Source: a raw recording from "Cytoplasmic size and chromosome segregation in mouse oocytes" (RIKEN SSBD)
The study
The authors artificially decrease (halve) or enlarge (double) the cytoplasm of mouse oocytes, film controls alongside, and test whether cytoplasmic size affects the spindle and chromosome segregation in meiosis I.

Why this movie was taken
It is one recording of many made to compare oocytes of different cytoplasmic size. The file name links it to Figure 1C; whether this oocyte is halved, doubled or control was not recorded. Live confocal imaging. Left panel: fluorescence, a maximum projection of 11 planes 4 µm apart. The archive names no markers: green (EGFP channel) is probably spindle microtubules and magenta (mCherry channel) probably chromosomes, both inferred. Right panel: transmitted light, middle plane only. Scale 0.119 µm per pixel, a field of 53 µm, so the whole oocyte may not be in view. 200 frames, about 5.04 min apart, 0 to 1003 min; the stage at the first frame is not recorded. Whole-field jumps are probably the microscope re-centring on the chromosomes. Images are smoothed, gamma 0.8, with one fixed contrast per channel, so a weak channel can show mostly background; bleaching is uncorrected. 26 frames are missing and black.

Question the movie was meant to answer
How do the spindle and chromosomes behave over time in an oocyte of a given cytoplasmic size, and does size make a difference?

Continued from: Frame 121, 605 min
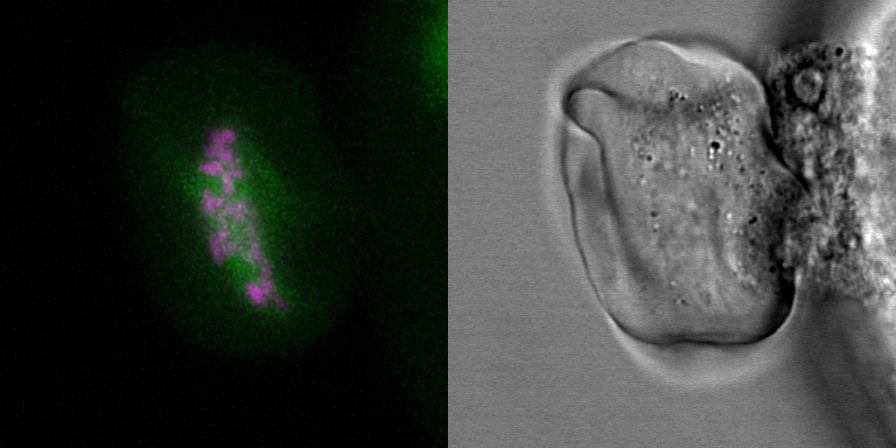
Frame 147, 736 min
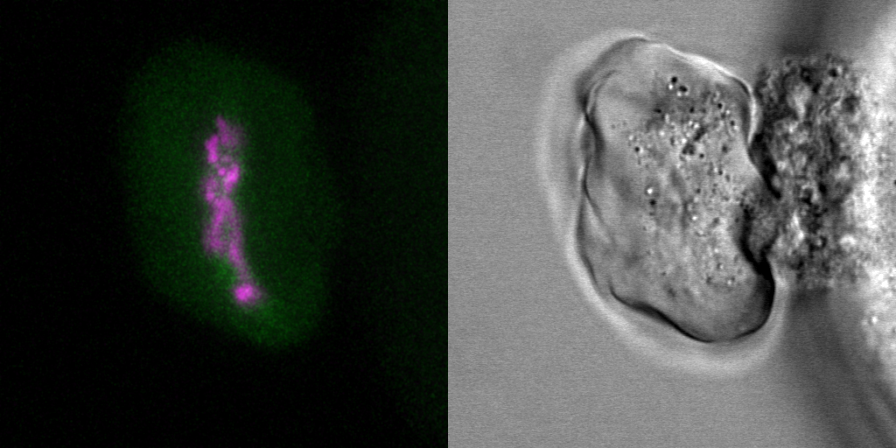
The polar body keeps a sparse sheet of microtubules along its condensed chromosomes but does not turn it into a bipolar spindle, and it becomes largely quiescent. The signal along the chromosome band falls by about a quarter until about 700 min, then holds steady, still well above the surrounding cytoplasm at 736 min. A slightly broader patch sits near one end of the band. Chromosomes probably still stabilise some polymer, but too little, or without the organizing centres, to form poles.

The chromosome band stays about 22 µm long, but its separate bodies gradually blur into a thinner, continuous strand, with a compact clump at one end joined by a narrow bridge. With no poles to organise them, the chromosomes probably adhere or decondense slightly; rotation could also overlap them. No nucleus forms, and sister chromatids show no collective separation.

The polar body narrows from about 28 to 24 µm, mostly by 650 min, then holds its folded shape, so its cortex has calmed. A rounded, granular knob about 6 µm wide, probably oocyte cortex, indents it at their contact. Whether they are still connected is not visible.

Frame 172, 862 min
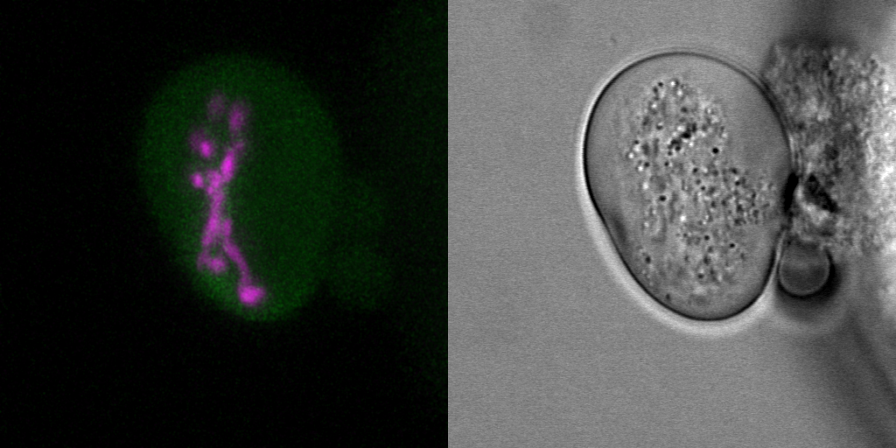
The polar body's cortex becomes active again, then abruptly relaxes into a smooth shape. A bleb appears on its free side at 796 min and is larger by 822 min. Rounded outgrowths also form at the oocyte contact; one ends as a sphere about 6 µm wide, and their faint microtubule-marker signal suggests they contain cytoplasm. Blebs form where pressure pushes out membrane poorly anchored to actin, but the contact outgrowths could come from either cell. Between 842 and 852 min the folds and free-side bleb vanish, leaving by 862 min an egg-shaped cell about 25 × 33 µm with granules set back from much of its edge. Its projected area has not grown, so loss of uneven actomyosin tension is more likely than swelling; early degeneration is possible.

The microtubules along the chromosomes hold steady until about 842 min, then fade by roughly a quarter by 862 min, so depolymerisation starts as the cortex relaxes. Both could reflect failing energy supply or ion control, which is a guess. The chromatin strand resolves into separate bodies at one end from 776 min and is branched at both by 862 min, arguing against decondensation. With no bipolar spindle, cell deformation or rotation probably spreads it rather than anaphase.

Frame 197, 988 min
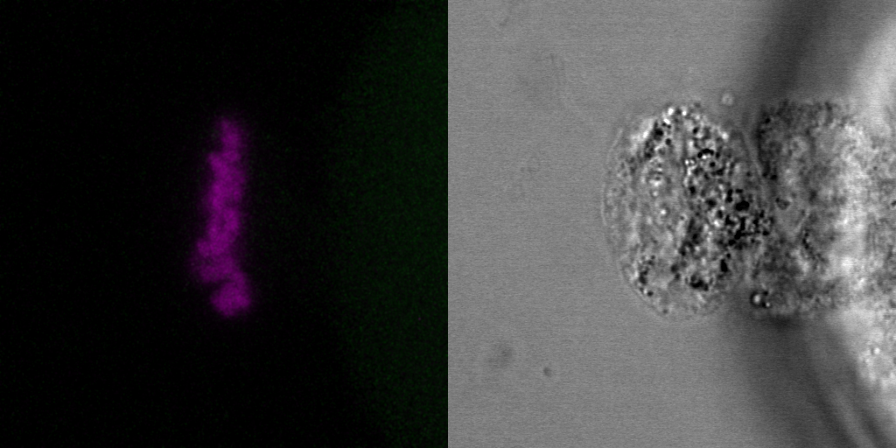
The polar body swells until its membrane fails, then collapses: a necrotic, lytic death. Its projected area is still flat at 867 min, then rises as the egg shape becomes a sphere about 34–35 µm wide by 927 min, nearly doubling its volume, while clear fluid separates the margin from a granular core still anchored at the oocyte contact. Water probably enters because failing ion pumps no longer balance solutes. The remaining microtubule signal along the chromosomes is lost by about 885 min, early in the swelling.

Rupture is abrupt: the diffuse microtubule-marker signal, present at 927 min, is gone at 932 min and the margin has become a thin ghost, as expected if soluble protein leaks out. The small sphere at the contact keeps its signal to 943 min, so it was sealed off from the polar body. The oocyte also keeps its faint signal, so bleaching is unlikely and the two main cytoplasms are probably sealed apart, supporting completed abscission. The ghost then shrinks to about 21 × 27 µm by 968 min.

The chromosomes stay behind, but from about 950 min they merge into a dimmer, thicker, blurred strand about 24 µm long. Their chromatin probably swells as ions equilibrate, so this is not nuclear re-formation or segregation. Slight further shrinkage follows by 988 min.

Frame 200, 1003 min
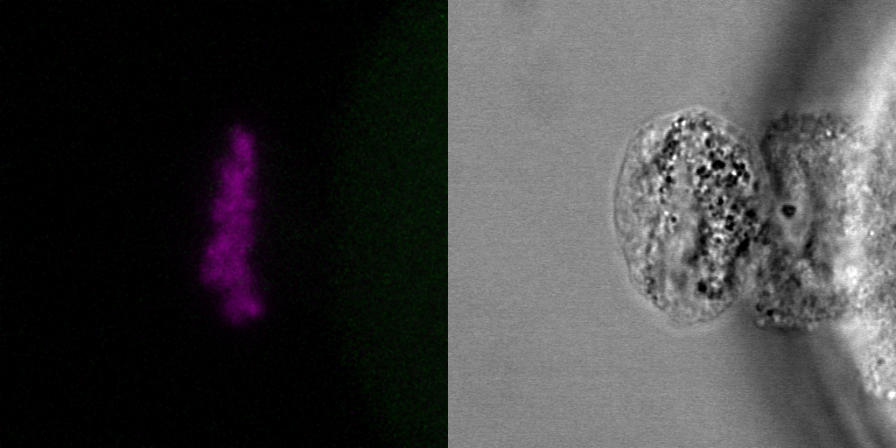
The dead polar body changes little more, so its collapse is essentially over: with a leaky membrane, it can no longer hold the osmotic gradient that swelled it. It remains about 18–19 by 26 µm, with a thin clear margin around the granules and no regained microtubule-marker signal.

The chromatin stays an aggregated strand about 24 µm long, lying along a granule-poor streak. Its terminal clump, still set off by a slight cleft at 993 min, now blends into the rest, probably through further swelling and adhesion, although rotation could hide the cleft. A dark granule sharpens in the smooth pocket at the oocyte contact, probably a focus change.

The oocyte keeps its faint diffuse signal, whose edge follows an arc about 100 µm across. If the cell is round, that is larger than an ordinary mouse oocyte of 70–80 µm [PMC4728387], though a locally flattened surface would exaggerate it. Its own chromosomes are outside the field, so its meiosis II state is unknown. The recording therefore shows a slow prometaphase, anaphase without visible laggards and a polar body that later died; with the size class unrecorded, it cannot link these to cytoplasmic volume.

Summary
A mouse oocyte divides its cytoplasm very unequally: it builds a spindle without centrioles, separates homologous chromosomes and discards one set in a polar body. This oocyte broke down its nucleus between 40 and 45 min. Microtubules then grew among and beside the chromosomes into a rounded mass by 111 min and an elongated spindle by 131 min. The bivalents moved for hours, forming a midzone band by about 297 min. The spindle then probably tilted, so the scattered bodies at 428 min may be a plate seen nearly face-on, while the chromosome set crept from about 18 to 12–13 µm from the cortex.

Homologues separated between 438 and 444 min, about 6.7 h after nuclear breakdown, and reached about 36 µm apart by 534 min. The cortex first raised two lobes, one over each set; the first sank back from 494 min as the spindle turned, and the second became the polar body. A ring, inferred rather than seen, probably pinched the midzone from about 12 µm at 489 min to 1.5–2 µm at 549 min. The polar body lost its half-spindle by about 605 min, kept sparse microtubules on its chromosomes until about 850–885 min, swelled after 867 min and lysed between 927 and 932 min.

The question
Partly for behaviour, hardly at all for the effect of size. The movie shows spindle growth and slow congression (111–323 min), homologue separation without visible laggards (444–464 min) and midzone pinching (494–549 min). Projection and tilt hide when alignment was completed, and equal segregation could not be counted.

The size class is not recorded, but the oocyte's outline is informative. Cytoplasm runs almost corner to corner at 0 min, so the cell is at least about 70 µm across, and its edge follows arcs of about 80–90 µm before nuclear breakdown and about 100 µm after 940 min. Two sibling recordings show oocytes only about 57–60 µm across, with spindles near 22–25 µm rather than the 34–38 µm reached here. Halving is therefore very unlikely here. Doubling is favoured, but control is not excluded: local curvature varies, and control spindles elsewhere average about 34 µm [PMC7341875]. The effect of size needs oocytes of known class.

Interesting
1. The set that first lay in a protrusion was kept, and the other was discarded, because the first lobe retreated as the spindle turned. Mouse meiosis II resolves two protrusions this way [PMC8448345]. I am confident of the exchange, not of its cause. Imaging active RhoA and actin in three dimensions while changing spindle angle would test it.

2. The polar-body chromosomes spread from a 10 µm clump into a 22 µm band by 605 min and held sparse microtubules for about four hours, yet no bipolar spindle formed. Scarce tubulin, weak CDK1 activity or lost organizing centres could explain this; I am unsure which. A CDK1 sensor and pericentrin label, or microinjected tubulin, would help distinguish them.

3. The polar body swelled, then lost its diffuse microtubule-marker signal within 5 min, while the oocyte and a small sphere at their contact kept theirs. This suggests lytic death after the cytoplasms had sealed apart. Lysis is likely; its trigger, possibly phototoxicity, is unknown. Test with propidium iodide, altered osmolarity, less light, and photobleaching across the contact beforehand.

